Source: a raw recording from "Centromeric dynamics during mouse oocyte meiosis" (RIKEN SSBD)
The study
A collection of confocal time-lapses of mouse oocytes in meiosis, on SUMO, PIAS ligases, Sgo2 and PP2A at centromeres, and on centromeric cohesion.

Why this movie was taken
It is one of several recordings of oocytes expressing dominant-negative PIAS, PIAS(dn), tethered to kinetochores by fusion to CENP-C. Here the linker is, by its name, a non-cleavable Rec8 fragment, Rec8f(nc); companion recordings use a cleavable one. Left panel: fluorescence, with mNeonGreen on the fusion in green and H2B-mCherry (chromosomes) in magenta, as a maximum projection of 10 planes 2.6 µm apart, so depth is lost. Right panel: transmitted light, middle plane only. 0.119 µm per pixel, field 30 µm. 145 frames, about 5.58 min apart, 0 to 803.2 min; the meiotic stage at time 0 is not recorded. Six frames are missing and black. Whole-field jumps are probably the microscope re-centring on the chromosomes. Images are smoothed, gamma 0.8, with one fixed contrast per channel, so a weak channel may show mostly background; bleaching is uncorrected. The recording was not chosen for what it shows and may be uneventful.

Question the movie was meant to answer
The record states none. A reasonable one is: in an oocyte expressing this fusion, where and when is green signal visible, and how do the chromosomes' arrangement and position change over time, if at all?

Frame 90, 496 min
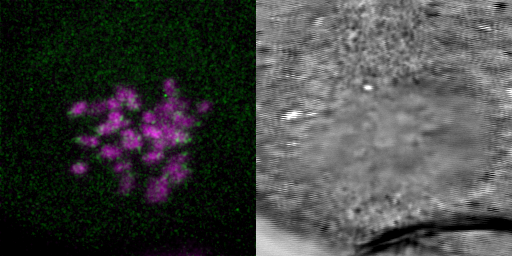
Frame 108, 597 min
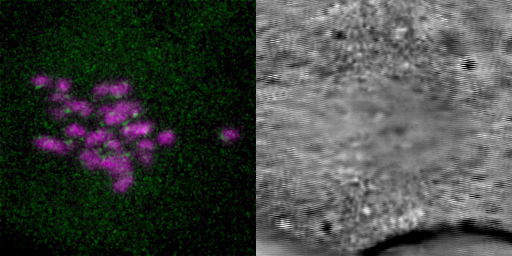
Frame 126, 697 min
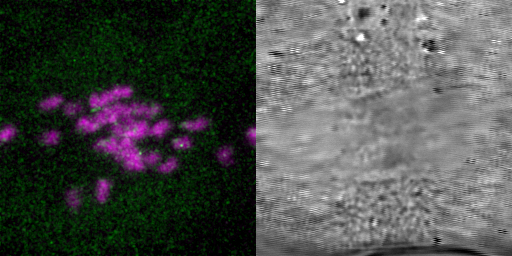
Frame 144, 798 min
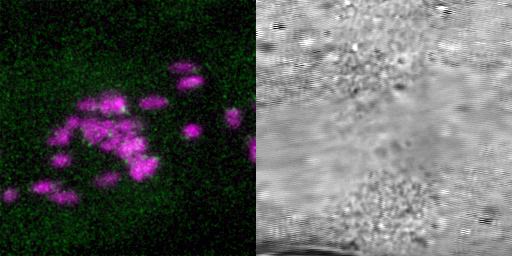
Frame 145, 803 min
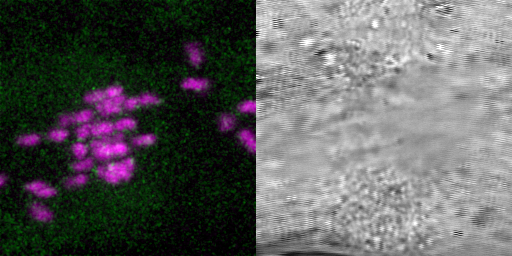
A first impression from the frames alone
Metaphase II plate never stabilises: a partial equatorial core coexists with chromosomes on both sides for hours. Seen: from 496 min the chromosomes stay scattered. A core forms by about 602-614 min and looks plate-like at 731, 775 and 798 min, yet many bodies remain outside it to the end and the core loosens again at 803 min. Known: mouse oocytes normally build and hold a metaphase II plate within a few hours of anaphase I. Inference: some chromosomes are bioriented while others cannot hold a bipolar attachment, either because sisters have lost cohesion or because kinetochore attachment is faulty. Two other oocytes with this fusion keep compact sets, so this could be variable penetrance, imaging damage or one poor oocyte.

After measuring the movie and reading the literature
Scattered chromosomes around a second-division plate for hours
After its first division this one mouse egg cell forms only a partial chromosome plate, with small separate chromosome pieces on both sides of it until the recording ends about five hours later; early separation of sister chromatids is the likeliest cause but was not directly seen.

What could not be tested comes first: no movie here shows sister kinetochores clearly, microtubules, depth, or an oocyte without PIAS(dn). The cause is therefore inference.

After anaphase I an oocyte should gather its 20 paired-chromatid chromosomes onto a metaphase II plate and hold them there. This oocyte does not. Anaphase I is at about 363 min; the retained set compacts and re-spreads from about 470-500 min. A core then forms across a granule-poor zone, with small bodies on both sides until the end at 803 min.

The observation holds: bodies detached from the main mass and over 7 um from its centre are present in 53 of 54 frames, average 5.7, and lie on both sides in 45. The same measure gives zero in 45 of 46 frames of L15 and in 18 of the last 20 of L25, and the ranking survives nine settings. The supposed loosening at 803 min is one frame. Projection cannot create sideways scatter, though it could hide scatter along the line of sight in the compact oocytes; re-centring does not change relative positions, and edge clipping lowers the count.

Three of five scorable oocytes scatter: L6, L51 and, more mildly, L30. Only one of the three scorable oocytes with this movie's construct name does, while both opened cleavable-linker oocytes do. This is too few for a claim about linkers.

For L6, early sister separation is the best explanation. Its outliers carry 0.65 of the signal of its own anaphase-I dyads (five bodies), 0.56 of the bodies in compact L15, and about one green focus instead of two. Against this, 0.38 of a bivalent lies midway between chromatid and dyad; outliers in L30 are as bright as its anaphase-I dyads; small isolated bodies also occur in compact L25; body number is 20-21 in all five oocytes; and fading green may lose foci. I put cohesion loss at 0.6 for L6 and leave L30 and L51 open; intact dyads with faulty attachment are the main rival.

The pattern is a known kind. Single chromatids scattering around a partial equatorial set, often realigning, are described after Rec8 degradation in mouse eggs (PMC9858517). The probable source paper, Ding et al. 2018, could not be read; PMC12436617 cites it for SUMO and PIAS being needed to maintain pericentromeric cohesin after anaphase I. What is left is a count of this pattern in a few oocytes of that experiment.

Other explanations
(1) Intact dyads with faulty kinetochore-microtubule attachment or a poor spindle: p 0.25. For: L30 and L51 outliers are near dyad size; a core forms but many bodies do not congress; the fusion sits on kinetochores. Against: L6 outliers are smaller than its dyads; L25 and L15 carry the same construct name and are compact. (2) Light damage or one poor oocyte: p 0.1. One poor oocyte is not enough, as 3 of 5 scorable oocytes on two recording dates scatter; light damage cannot be excluded without a control. (3) Slow but normal alignment: p 0.05. L6 still has ~7 detached bodies 330-440 min after anaphase I; L15 is compact within about 2 h. (4) Projection or orientation: cannot create lateral outliers, but could hide outliers along z in L25 or L15 if their plates are seen end-on, which would weaken the contrast between oocytes. (5) Early anaphase I: L6 divides at ~363 min, others at ~430-495 min, but L30 and L51 scatter without it.

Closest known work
Nearest opened: PMC9858517 (passages): Rec8 degradation in metaphase II mouse eggs; single chromatids separate and scatter, many stay near the equator, ~62% of misaligned ones realign within 3 h, some cycle between spindle sides. Same: live partial equatorial core with bodies on both sides. Differs: acute Rec8 loss, 3D, known single chromatids. Left as new: only the count of this pattern in oocytes carrying PIAS(dn)-Rec8f-CENP-C. PMC12436617 (passages): uninhibited separase gives many single chromatids in MII; cites Ding 2018 for SUMO/PIAS. PMC8629431 (passages): removing centromeric REC8 gives single chromatids after meiosis I. PMC11442388 (abstract only): Aurora B/C pools maintain MII alignment, relevant to the attachment rival. Ding 2018: not opened, same perturbation.

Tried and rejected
LoG blob count: oversegments (45-70 for 20 bivalents) and gives 39-45 in every MII oocyte. Peaks >7 um with that detector did not separate compact from scattered oocytes; replaced by detached bodies, robust over nine settings. Watershed body number 20-21 at MII in all five, so no excess of bodies is shown directly. Watershed body intensity relative to own MI: L6 0.44, L51 0.65, L25 0.71, L30 0.77, L15 0.83; only L6 stands well apart. Chromatin/outlier ratio (28.8 in L6, but 33.5 in compact L25, n=6) is dropped as evidence for extra bodies. Isolated-body selection favours small, lone objects. Green retention did not sort scattered from compact oocytes. Outliers could not be tracked at 5.6 min, so exchange with the core is not shown.

